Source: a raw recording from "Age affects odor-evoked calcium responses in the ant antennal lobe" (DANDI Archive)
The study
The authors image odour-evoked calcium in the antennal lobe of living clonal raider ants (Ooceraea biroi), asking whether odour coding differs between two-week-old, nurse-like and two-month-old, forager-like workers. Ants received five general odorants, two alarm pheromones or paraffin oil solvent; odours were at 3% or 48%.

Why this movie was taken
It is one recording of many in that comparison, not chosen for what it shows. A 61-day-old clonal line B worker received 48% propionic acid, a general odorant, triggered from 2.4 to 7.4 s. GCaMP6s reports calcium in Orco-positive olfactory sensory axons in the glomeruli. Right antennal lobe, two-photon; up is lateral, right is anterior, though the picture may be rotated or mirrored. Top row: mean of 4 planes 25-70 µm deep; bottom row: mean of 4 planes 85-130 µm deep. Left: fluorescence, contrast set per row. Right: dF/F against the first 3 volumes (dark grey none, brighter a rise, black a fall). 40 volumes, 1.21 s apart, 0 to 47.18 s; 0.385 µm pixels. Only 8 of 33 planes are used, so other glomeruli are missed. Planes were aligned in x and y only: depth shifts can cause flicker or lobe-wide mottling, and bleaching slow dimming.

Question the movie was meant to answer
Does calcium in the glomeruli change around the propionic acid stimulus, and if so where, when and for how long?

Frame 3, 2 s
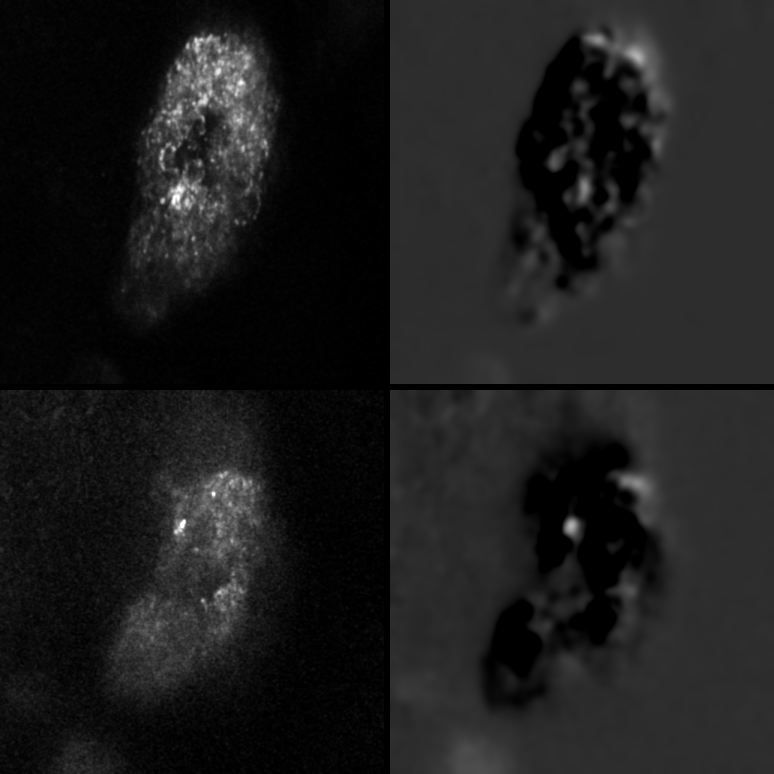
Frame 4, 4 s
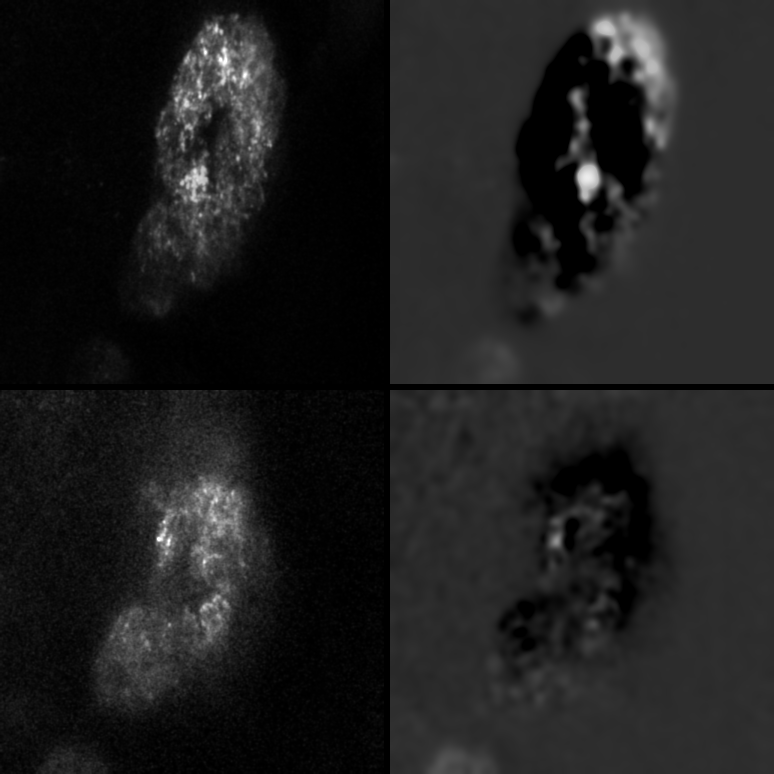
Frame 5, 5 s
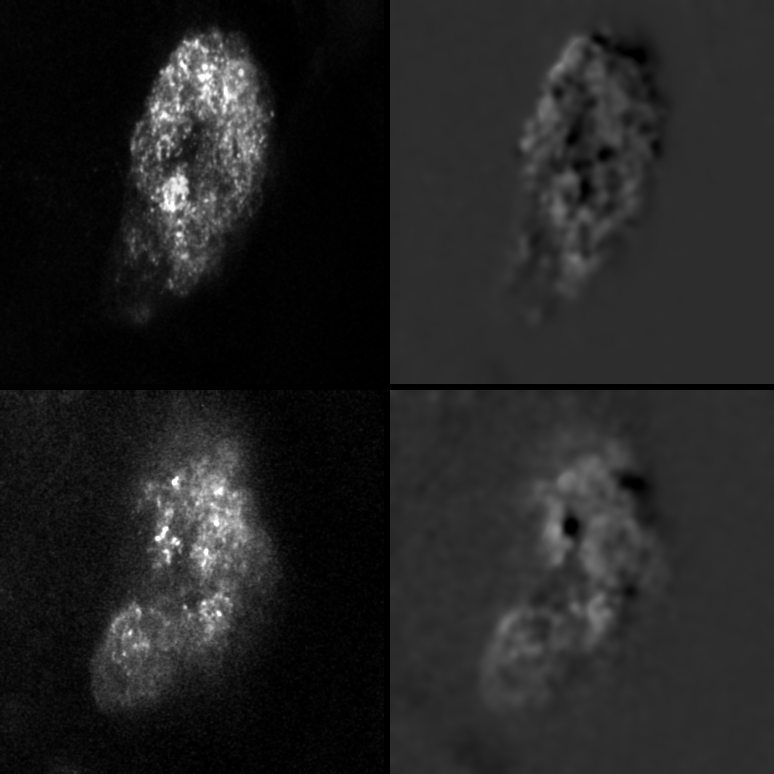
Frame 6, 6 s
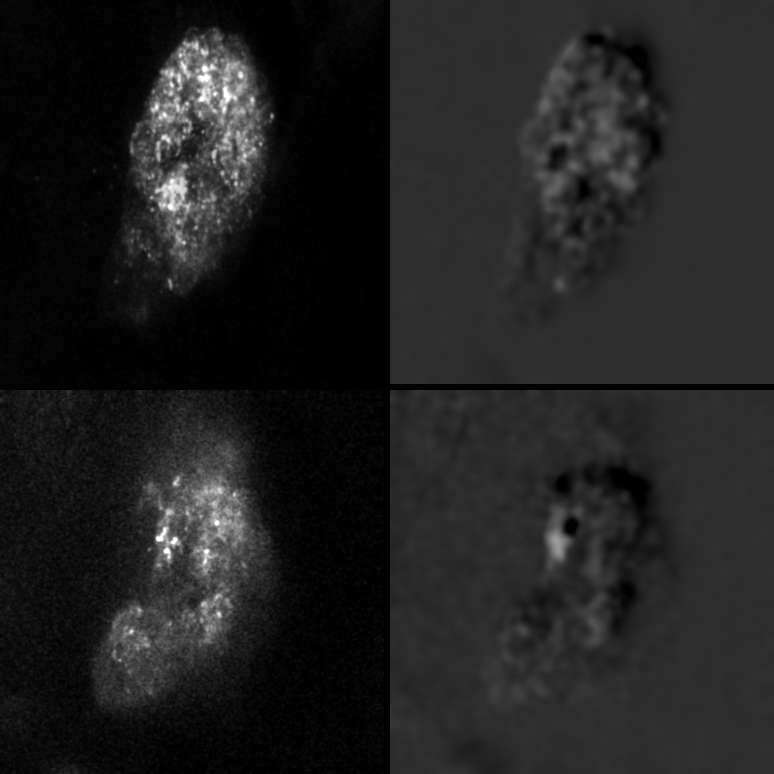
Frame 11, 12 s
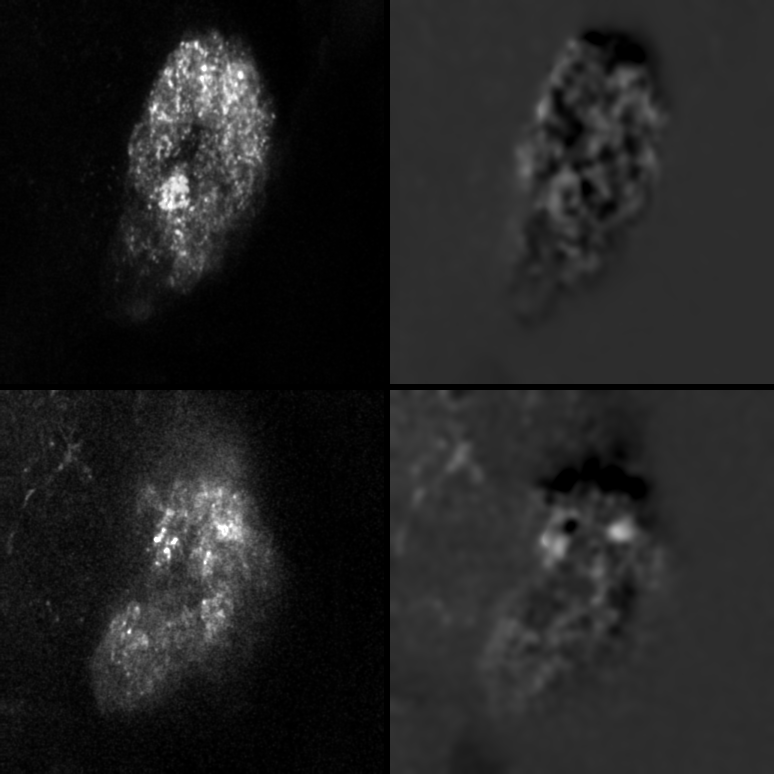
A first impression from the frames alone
A hidden roughly 5 s cycle may link the small depth dips to the large excursions. The notes call the five large excursions irregular. Weaker deep-margin losses fall between them. Losses are strongest or begin near 2, 6, 12, 17, 23, 29, 33, 38 and 44 s, which is 3 to 5 volumes apart. Between them the margin refills, for example at 10, 15-16, 22, 27-28, 30-31, 36 and 42 s. Small dips before 23 s and at 29 s could therefore be weak beats of one motor or circulatory rhythm, and the late 'acceleration' could be growth in amplitude rather than in rate. At 1.21 s per volume, a faster heartbeat or pumping rhythm could also alias to this period. The dips were picked by eye and are few, so chance is possible.

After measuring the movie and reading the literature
Ant brain jerks; five-second beat unproven
In one 48-second recording the ant's brain lurched out of the imaged planes five times, the last four 5 to 10 seconds apart, and four small dips look partly like weak versions of the same movement, but tests do not establish a steady five-second rhythm.

Whether one steady 5 s rhythm links the small dips to the large lurches is not established, and the test that would settle it, depth per volume from all 33 planes, cannot be run on the 8 averaged planes supplied.

What is seen is that this ant's antennal lobe lurches five times. In 5 of 5 events, texture in both depth slabs is lost or shifts sideways, deep fluorescence falls to 46-65% of the median, and the lobe recovers within one to three volumes. Interleaving the slabs shows single troughs of roughly one to three seconds, arguing against an aliased heartbeat for these events; plane order is inferred. This is movement, not calcium.

Four weaker dips in the deep slab, at frames 6, 11, 15 and 25, are real but modest, and the top slab barely changes. All four resemble the lurch flanks with the same sign. That is partly circular: margin dimming and the shape score correlate at -0.95. In interior tissue not used to choose them the match is 0.75, 0.13, 0.35 and 0.29, still above other quiet frames as a group (p 0.008), while 6 of 21 other frames equal or exceed the weakest. In the same ant's ethanol movie 2 of 4 quiet dips match and 2 do not. Small jitter of the same kind is likelier than not, but no proof of beats.

For a rhythm: a 5.2 s peak, mainly from the last four lurches. Against: five events fit a clock this well by chance 10% of the time; the quiet stretch is not significant in any region (p 0.06-0.44), though power is low; the outer side shows no significant peak over the movie (p 0.30); and minima are no more regular than noise. A clock set by the last four lurches places the first, near the odour trigger, within 0.04 cycle, but only 3 of 4 small dips within a quarter cycle (half expected), and quiet frames before it fit no better than random clocks at p 0.09-0.20. None of 5 other movies has the rhythm; 1 of 5 has large lurches.

Averaging planes, xy-only alignment and a first-three-volume baseline that includes displaced frame 3 could create or reshape the small dips and the dF/F mottling; alignment error can add to the jumps. They are unlikely to create the lurches, which are in raw fluorescence. The 1.21 s rate and 47 s excerpt limit any 5 s claim to about nine cycles.

Cause is untested: struggling, mouthparts and circulation all remain open. The nearest paper opened shows axial movement mimicking activity in mice; mosquito circulation has a similar time scale, a lead only. The source Methods mention motion exclusion, not timing, in passages read. Claims cover this one movie.

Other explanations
1. Irregular movement that became frequent, plus chance dips: 0.60. For: random refractory events fit a clock as well in 10% of draws; 0 of 5 other movies rhythmic; intervals shorten about 21 to 5-6 s. Against: late peak p 0.005; first excursion falls in phase.
2. Fast rhythm aliased to 5 s: 0.05 for large excursions. They are single troughs below 0.85 for about 1.2-2.9 s when slabs are interleaved; shallow-first order is smoother in 5 of 5 (order inferred). Not excluded for single-slab dips.
3. Odour-evoked calcium loss: under 0.03. Against: lateral displacement, recurrence to 46 s, absence in 3 of 3 other propionic acid movies.
4. Alignment failure alone: 0.05. Texture match stays low after re-registration in large-excursion frames (0.31-0.65), but alignment error probably adds to the jumps.
5. Small dips as slow drift, glomerular response or noise: 0.35. For: frames 11-17 form one broad depression, top slab unaffected.

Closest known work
PMC7318612 (opened) is nearest: axial movement during running produces false fluorescence changes in mouse imaging. Same: movement mimics activity. Differs: mouse, behaviour recorded, no 5 s rhythm. What is left as new is only a possible periodicity in one ant movie, unproven.
PMC2944847 (opened): mosquito abdominal contraction bouts average 2.83 s and heart forward plus reverse phases 3.96 + 2.30 s, about 6.3 s. Similar time scale; different insect, no brain movement; a lead only.
PMC12214772 (opened): brain motion in crawling fly larvae, used as a phase clock. Differs: unrestrained larva.
PMC11265976 (opened): same dataset, motion exclusion only.
PMC2841603 and PMC10577024 (opened): ant antennal lobe imaging and ant feeding apparatus; no match for the movement or frequency words searched.
PMC11525290: cockroach antennal heart, listing only.

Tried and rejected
Matching deep to shallow slab for z sign: slabs barely resemble each other (r about 0.13), no resolving power. Phase test with simple shuffle (p 0.004-0.08): replaced by the weaker random-clock null. Shape match as independent evidence for beats: weakened by the circularity control and by 2 of 4 in the ethanol movie. Interval regularity: no better than noise. First registration script failed.

